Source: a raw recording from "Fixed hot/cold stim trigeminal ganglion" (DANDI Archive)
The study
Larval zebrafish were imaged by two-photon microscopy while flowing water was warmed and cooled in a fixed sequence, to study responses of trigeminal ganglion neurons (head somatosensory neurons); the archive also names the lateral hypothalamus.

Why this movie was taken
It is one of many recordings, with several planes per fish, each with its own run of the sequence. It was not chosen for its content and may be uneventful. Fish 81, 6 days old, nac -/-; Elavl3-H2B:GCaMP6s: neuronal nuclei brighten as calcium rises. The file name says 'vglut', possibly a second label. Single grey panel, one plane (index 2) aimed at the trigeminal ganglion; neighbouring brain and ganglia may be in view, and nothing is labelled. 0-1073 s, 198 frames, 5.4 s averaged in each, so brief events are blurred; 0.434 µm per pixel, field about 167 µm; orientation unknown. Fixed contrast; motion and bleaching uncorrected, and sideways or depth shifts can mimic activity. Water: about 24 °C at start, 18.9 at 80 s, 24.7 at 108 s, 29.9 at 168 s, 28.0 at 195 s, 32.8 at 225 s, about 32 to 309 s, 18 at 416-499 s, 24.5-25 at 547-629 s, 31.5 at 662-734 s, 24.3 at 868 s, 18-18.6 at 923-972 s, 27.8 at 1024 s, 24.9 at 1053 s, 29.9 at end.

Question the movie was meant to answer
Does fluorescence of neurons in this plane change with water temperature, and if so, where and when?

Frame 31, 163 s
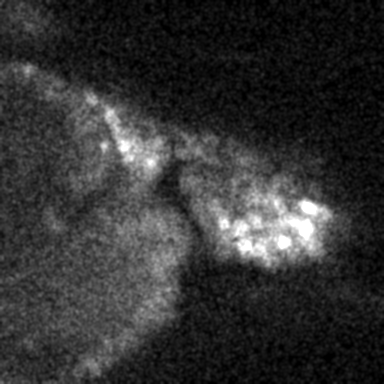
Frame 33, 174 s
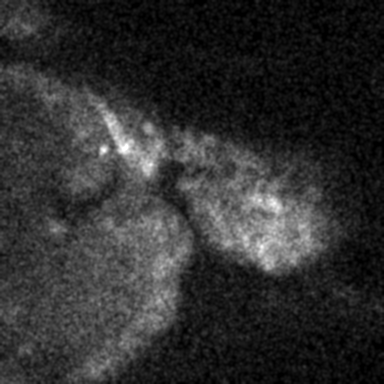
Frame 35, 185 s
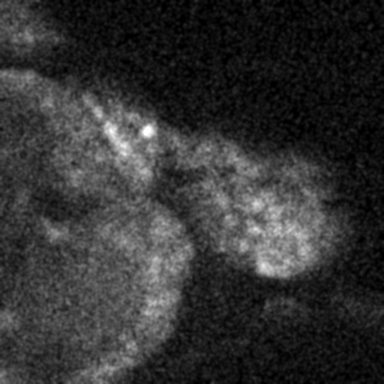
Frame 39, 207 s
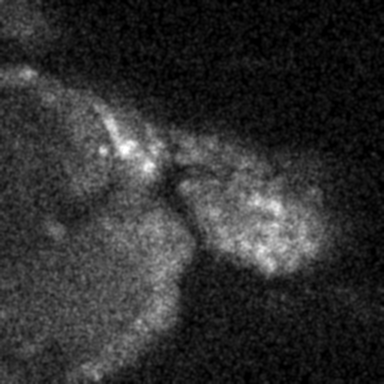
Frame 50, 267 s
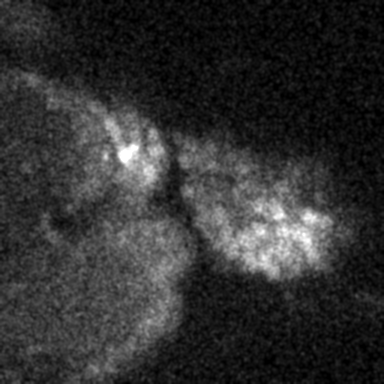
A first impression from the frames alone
Synchronous, intermittent bursts of ganglion neurons clustered in heat. Seen: many nuclei light up together at 163, 218, 234, 267, 283, 327, 376, 664, 703, 719 and 757 s and dim within about 5-15 s, with the brain's depth nearly constant. Ten of the eleven begin at 29 °C or above, but the signal is not held during steady heat, and intervals are irregular. Inference: this looks less like a temperature code than a shared trigger, such as heat-provoked struggling that excites touch neurons, or intermittent firing of nociceptors. The brain jolts at 267 s and around 381 s, which favours movement for those events.

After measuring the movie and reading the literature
Head ganglion cells flash together, mostly in heat
In all six recordings from five larval zebrafish, one group of head-ganglion cells, lying apart from the cold-responding cells, flashed together for a few seconds at irregular times; most flashes came in warm water in three fish and about half in a fourth, but only one of seven in the fifth, and the cause, perhaps struggling, was not shown.

What cannot be tested here comes first: there is no tail record, no paralysis and no faster imaging, so the cause of these flashes is inferred.

What is seen is firm. In the outer, lower part of the ganglion, discrete nuclei brighten within one 5.4 s frame at eleven times and have nearly returned in the next. The neighbouring brain is flat, so shift, focus or averaging did not make them, though averaging limits 'together' to 5.4 s. Nine of the eleven exceed the chance limit for simultaneous onsets. The cells taking part vary. Ten of eleven begin at 29 C or above, in 27% of the frames (p=0.020), and the signal is not held through steady heat.

All five other movies show such flashes, though fish 53 has only two regular participants. Heat clustering is clear in three of five fish (81, 45, 53), partial in fish 60 (10 of 21, p=0.096), and absent in fish 80 (1 of 7). Heat is therefore neither required nor a steady drive.

The flashing cells are not the cold-responding cells. Of 29 flash sites in six movies, one is also cold-responding, and flash sites lie lower in every movie (significant in five).

Synchrony at irregular moments suggests a shared trigger. Measured in brain away from the ganglion and matched for temperature, displacement at flashes exceeds chance in four of six movies, but not in fish 60 or fish 45 plane 1. It is modest: 20 of 74 flashes are in the top tenth of motion where about 7 are expected, 18 fall below the median, none of the main movie's eleven reaches the top tenth, and similar jumps occur without flashes. Movement is thus associated, not shown as the cause. I give movement-driven afferents 55%, intermittent heat nociceptors 20%, an internal or efferent drive 18%, and a rig disturbance 6%; a disturbance locked to the programme is not supported, because flashes do not coincide across fish beyond chance (22 against 20.5, p=0.375).

The nearest paper opened reports strong spontaneous trigeminal transients in paralysed larvae, source unknown, and dopaminergic fibres reach this ganglion, so an internal source stays open. Ordinary bout frequency does not rise above 26 C, so stronger struggles would be needed. New here, as far as found, are the synchrony, the warm bias in most fish and the separation from cold cells. The main zebrafish heat-circuit paper could not be opened, and no paper for this dataset was found. Cell identity is unlabelled; lateral line or facial neurons may be included. Averaging over warm periods could mislabel these cells as heat sensors. Fast imaging with tail and jaw tracking, then paralysis, would decide.

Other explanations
(a) Heat-sensitive nociceptors firing intermittently and driving the struggle, about 20%. For: heat clustering in 3 of 5 fish. Against: synchrony at irregular times in steady temperature; 1/7 in fish 80. (b) Intrinsic or efferent-driven synchronous firing, warm-promoted in most fish, about 18%. For: spontaneous trigeminal transients in paralysed larvae (PMC10423815); 18 of 74 flashes have below-median motion; two movies show no motion excess. Against: motion excess in 4 of 6 movies. (c) Flow or rig disturbance hitting the fish, about 6%. A disturbance locked to the programme should repeat across fish; same-frame coincidences across fish are 22 against 20.5 expected after +/-5-frame jitter (p=0.375). Untimed bubbles or knocks remain possible and would also give motion. (d) Drift, focus or averaging artefact, <1%. Identity caveat: the lower lobe may include lateral line or facial neurons (the anterior lateral line ganglion lies next to the trigeminal, PMC10423815, PMC5868122); 'touch' is an inference.

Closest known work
Nearest, PMC10423815 (opened, long passages): two-photon imaging of trigeminal and lateral line ganglia in paralysed 4 dpf larvae; touch excites trigeminal cells strongly, water jets do not; strong spontaneous trigeminal transients of unclear source. Same: ganglion, brief transients. Left as new here: synchrony, warm clustering in most fish, and placement apart from cold cells (that paper found no anatomical map of its touch types). PMC5868122 (opened, passages): dopaminergic fibres reach the trigeminal ganglion; anatomy only. PMC8456632 (opened, passages): at 18-33 C turns become larger and more frequent when warm, but bout frequency and travel are unchanged above 26 C, so routine swimming (about 1 bout/s) does not match about 2 flashes/min. PMC12633415 (opened, passages): trpa1b-labelled trigeminal neurons respond to heat >37 C in paralysed larvae, hotter than here. PMC12222022 (opened, passages): mouse trigeminal neurons segregate gentle touch from heat. PMC9522796 (opened, passages): neonatal mouse trigeminal spontaneous activity, mostly unsynchronised. PMC5985529 (Haesemeyer 2018, zebrafish heat-swimming circuit): attempted, not available; the main gap. PMC8530527, PMC6947483: abstracts only.

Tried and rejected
Drift, focus, repeated frames and bleaching as source (rejected). Brain residual intensity as motion measure: only frame 50 stands out, not support for movement in general. Pooled motion rank of a check (mean 0.71, 65 values): dropped, because it included four wrongly grouped cold events in fish 53 and treated flashes as independent; replaced by a check per movie. Pooled heat count 54/76 (p=0.02): weak, all movies share one stimulus shape. Direction of flash-frame displacement is not one consistent sign. Programme-locked disturbance: not supported. Averaging: 13 raw frames (5.4 s) are merged, so 'together' means within 5.4 s and sub-second sequences are invisible; averaging or fixed contrast cannot create discrete nuclei brightening beside flat brain, and the whole recording is used, not an excerpt. Unrun, because impossible here: tail tracking, paralysis, faster frames, cell-type labels.

